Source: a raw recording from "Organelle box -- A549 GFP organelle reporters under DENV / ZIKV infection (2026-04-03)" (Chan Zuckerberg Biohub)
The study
Live A549 human lung adenocarcinoma cells, each well carrying one GFP-tagged organelle marker, were imaged in 3D every 6 hours on a spinning-disk confocal, in two uninfected wells and in wells given Dengue or Zika virus. The collection allows a marker to be compared across these conditions. With this marker there are 17 uninfected, 8 Dengue and 9 Zika fields.

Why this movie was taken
It is one uninfected control field, well B4; no virus is involved. Left panel: GFP-tagged RPL36, a marker for ribosomes, as the archive's maximum projection, which may not span the cells' whole depth; reduced in size, gamma 0.7, fixed contrast, brightest parts can saturate. Right panel: label-free phase of the same field, one plane. Scale 0.352 µm per pixel. Only 4 frames, at 0, 6, 12 and 18 h after the first frame, so cells can move, divide or detach unseen between frames. Bleaching, drift and focus are not corrected. Fields of one well may overlap and are not independent replicates. Nobody chose this field for what it shows; it may be uneventful.

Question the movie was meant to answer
In uninfected cells, how are the RPL36 signal and its distribution, cell shape and cell number arranged, and do they change over 18 h, as a baseline for the infected wells?

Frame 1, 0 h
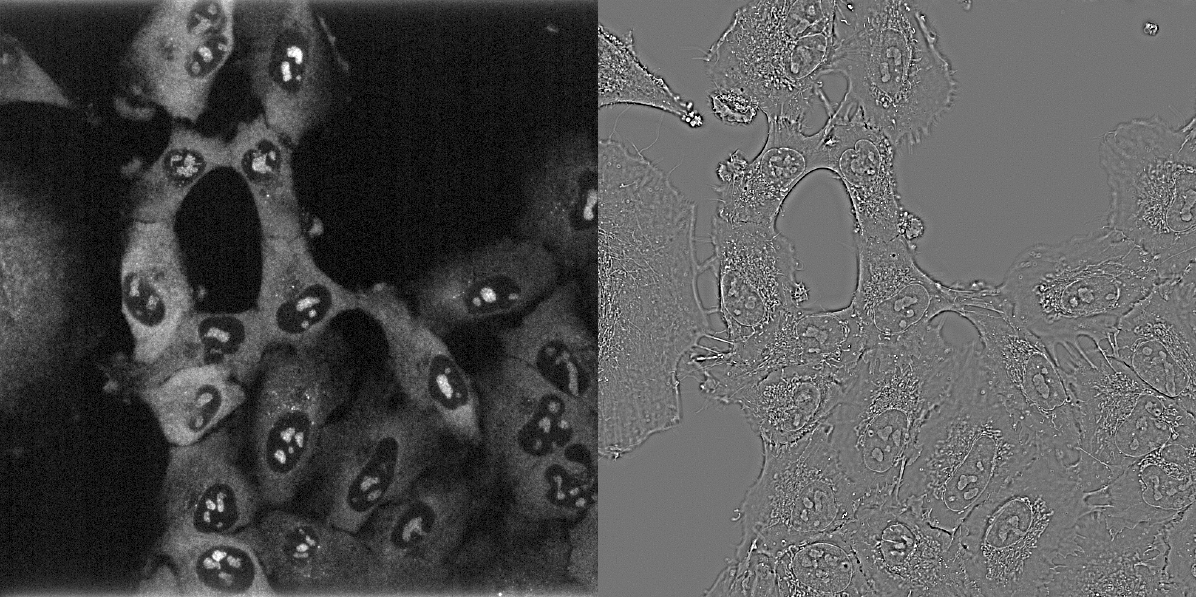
These A549 cells are running ribosome production at steady state, and RPL36-GFP marks both ends of the pathway. RPL36 is a protein of the large (60S) subunit. From other work, it is made in the cytoplasm, imported into the nucleus and assembled onto rRNA in nucleoli, and the finished subunits are exported to translate. The frame fits that route: nucleoli hold the strongest signal, the cytoplasm carries a diffuse pool of ribosomes, and the nucleoplasm between them is dark, as expected if subunits pass through without accumulating. The tag cannot separate assembled ribosomes from any free RPL36.

Nucleoli range from one compact body to several irregular lobes per nucleus, and cytoplasmic signal differs between neighbours, probably through expression level or cell thickness. A few cells also contain small cytoplasmic puncta of unknown identity.

The cells form an incomplete epithelial sheet, with about twenty nuclei visible. Stretched cells bridge an oval gap, their concave free edges suggesting tension between adhesions, while others spread ruffled margins onto bare substrate. A very large, flat cell lies beside them, its long fibres in phase probably actin bundles. Small rounded bodies at the margins may be dying cells or fragments. No mitotic figure is evident.

The later frames test whether this organisation holds without virus.

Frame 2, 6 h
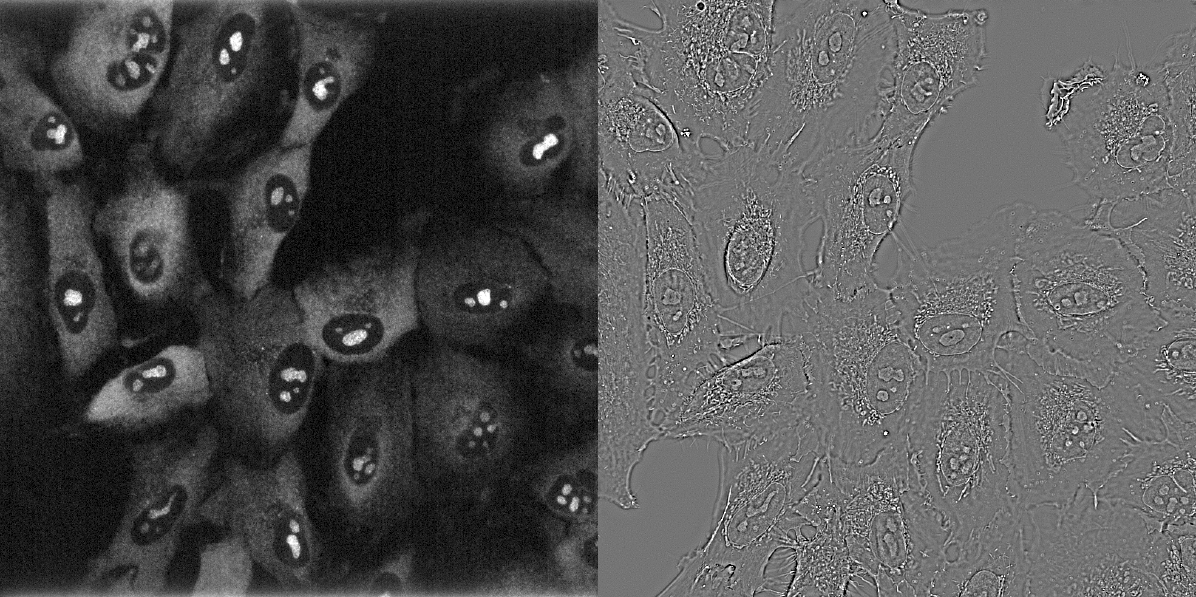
The epithelial sheet has rearranged and spread, while its ribosome pathway keeps the same organisation. The ring of stretched cells around the oval gap is gone: phase shows thin lamellae over most of the former gap, with only a narrow slit left between neighbouring cell bodies. Visibly open substrate falls from about a quarter of the field to about an eighth. This probably reflects actin-driven crawling and spreading, perhaps helped by tension at the free edges. Two cells above the former gap, recognisable by their nuclei, lie about 20 µm closer to the large flat cell's side, whereas a cell across the sheet with a similarly recognisable nucleolar pattern stays within about 2 µm. The cells therefore moved relative to one another, which drift of the whole field cannot produce. With six hours unseen, the closure route and the fate of most ring cells cannot be followed. Thin lamellae carry little RPL36 signal, so the dark patches between cells need not be bare substrate. Open substrate remains at two margins.

About twenty nuclei are still visible, with no mitotic figure, so coverage seems to come mainly from spreading and migration; division or entry from outside the field cannot be excluded. RPL36 is still strongest in most nucleoli, with a dark nucleoplasm. One compact cell beside the former gap has nucleoli hardly brighter than its cytoplasm. Lower 60S assembly, early nucleolar disassembly or a different nuclear depth could explain this.

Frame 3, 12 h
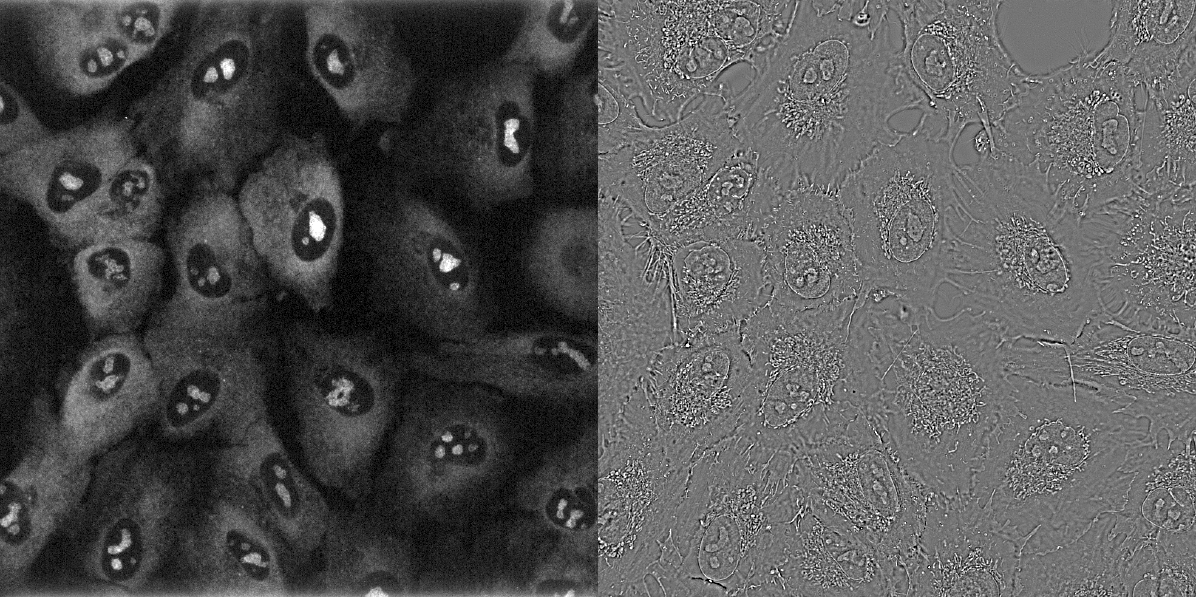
The cells have nearly completed the sheet, closing most of the open substrate while still making ribosomes in the same pattern. The wide opening toward the upper margin is reduced to a cell-bordered gap at the field edge plus small holes, and the lower-left opening is covered. Thin, weakly labelled lamellae fill much of this area, so continued actin-driven spreading and crawling is probable.

About twenty-five nuclei are now visible, slightly more than before. Entry from outside or unseen division could explain this; no mitotic figure is evident. Two small adjacent cells lie near the former position of the compact cell with dim nucleoli, and both have irregular, relatively dim nucleoli. They could be its daughters rebuilding nucleoli after mitosis, which would favour early nucleolar disassembly at 6 h, but their lineage is untraceable.

Elsewhere RPL36 remains concentrated in most nucleoli, with a dark nucleoplasm and diffuse cytoplasmic pool. Nucleolar shape still varies, including one lobed body with a dark centre.

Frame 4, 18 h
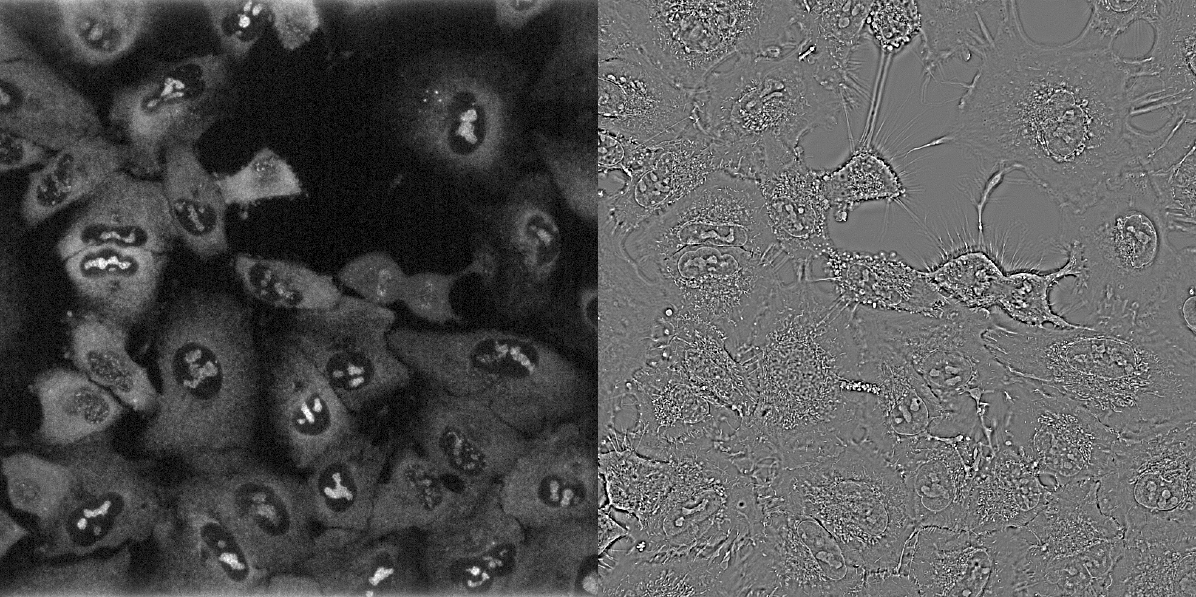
The cells are now dividing or freshly divided in several places, and the nearly closed sheet has reopened locally. Over thirty nuclei are visible, up from about twenty-five. At the edge of a new gap, two compact bodies are joined by a broad waist with RPL36 running through it; each holds a few RPL36 clumps but no clear, dark nucleoplasm, as expected while nuclei re-form during or just after cytokinesis. Two abutting cells elsewhere carry mirror-image, elongated nuclei with bright, bar-shaped nucleoli, probably daughters further on. At least six other nuclei, several in neighbouring pairs, hold dim, granular or fragmented RPL36, probably nucleoli being rebuilt: from other work, nucleoli begin to form in telophase and mature through early G1 (PMC7957619). This strengthens the division reading offered at 12 h. No metaphase or anaphase is caught, and entry from outside may also contribute.

The gap, roughly 80 µm across, lies where cell bodies and lamellae sat before. Fine radial spikes run from the waisted pair and another compact border cell onto the substrate. They are probably retraction fibres: cells rounding for mitosis stay attached by such fibres, and daughters respread along them (PMC7614879). Mitotic rounding may therefore have opened part of the gap; migration or unseen detachment could also contribute. Two compact cells, both brighter than most neighbours, are joined across it by a tether about 35 µm long that carries almost no RPL36. It could be a stretched connection between sisters or a thick retraction fibre.

Established nucleoli still concentrate RPL36, so uninfected controls can include dim-nucleolus cells and open gaps without virus.

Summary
A549 cells make 60S subunits in nucleoli and export them to translate, and RPL36-GFP traces this as bright nucleoli, a dark nucleoplasm and a diffuse cytoplasmic pool. That layout held in most cells throughout, while the sheet around it changed. At 0 h about twenty nuclei lay in an incomplete sheet whose stretched cells bridged an oval gap. By 6 h thin lamellae covered most of the gap, and by 12 h the sheet was nearly closed, with about twenty-five nuclei. Crawling and spreading probably did most of this: between 0 and 6 h some cells shifted about 20 µm while another held its place, which drift of the whole field cannot explain. At 18 h over thirty nuclei were visible, including a waisted pair probably in or just past cytokinesis, a mirror-image pair, and small neighbours with dim, granular nucleoli, consistent with recent division and nucleolar rebuilding. A local gap also opened, edged by compact cells with probable retraction fibres, so mitotic rounding may have helped open it. No metaphase or anaphase was caught.

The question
Partly answered. All four frames show the baseline: RPL36 strongest in most nucleoli, low in the nucleoplasm and diffuse in the cytoplasm, with large differences between cells. Visible nuclei rose from about twenty (0 and 6 h) to about twenty-five (12 h) and over thirty (18 h); division probably contributed by 18 h, but its share cannot be separated from entry at the field edges. Substrate that looks open in phase fell from about 25% of the field to 13% and 2%, then rose to about 4%. Cells were mostly spread through 12 h; at 18 h many were smaller, and some at the gap were compact. Dim or granular nucleoli were most numerous at 18 h, so this is not a strictly constant baseline. Field-averaged RPL36 signal changed by only about a tenth. Total RPL36 per cell is unresolved, because projection depth, focus and bleaching are uncorrected. One field cannot represent the wells.

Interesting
1. Several adjacent cells at 18 h form similar-looking pairs with dim or granular nucleoli, beside the waisted pair. Divisions may have clustered here in time, but a well-wide synchronous wave is doubtful: another uninfected field of this well shows a similar waisted pair at 0 h, and one of the other uninfected well shows granular pairs at 12 and 18 h. Recent division is likely for the waisted and mirror-image pairs; clustering is speculative. Imaging every 10 minutes with a DNA dye and a cell-cycle reporter would test it.

2. One cell near the upper edge appears to contain two nuclei, each with nucleoli, from 0 to 12 h. It may be binucleate after failed cytokinesis, or two overlapping cells. I am moderately sure it is the same cell. Membrane and DNA labels in full 3D stacks would decide, and would show whether RPL36 content scales with nuclear number.

3. Two compact, bright cells are joined across the 18 h gap by a tether about 35 µm long that carries almost no RPL36. It could be a persistent intercellular bridge between sisters, or a retraction fibre left as the sheet parted. Confidence is low. Tubulin, actin and midbody markers with frequent imaging would distinguish these, and cutting the tether by laser would test for tension.

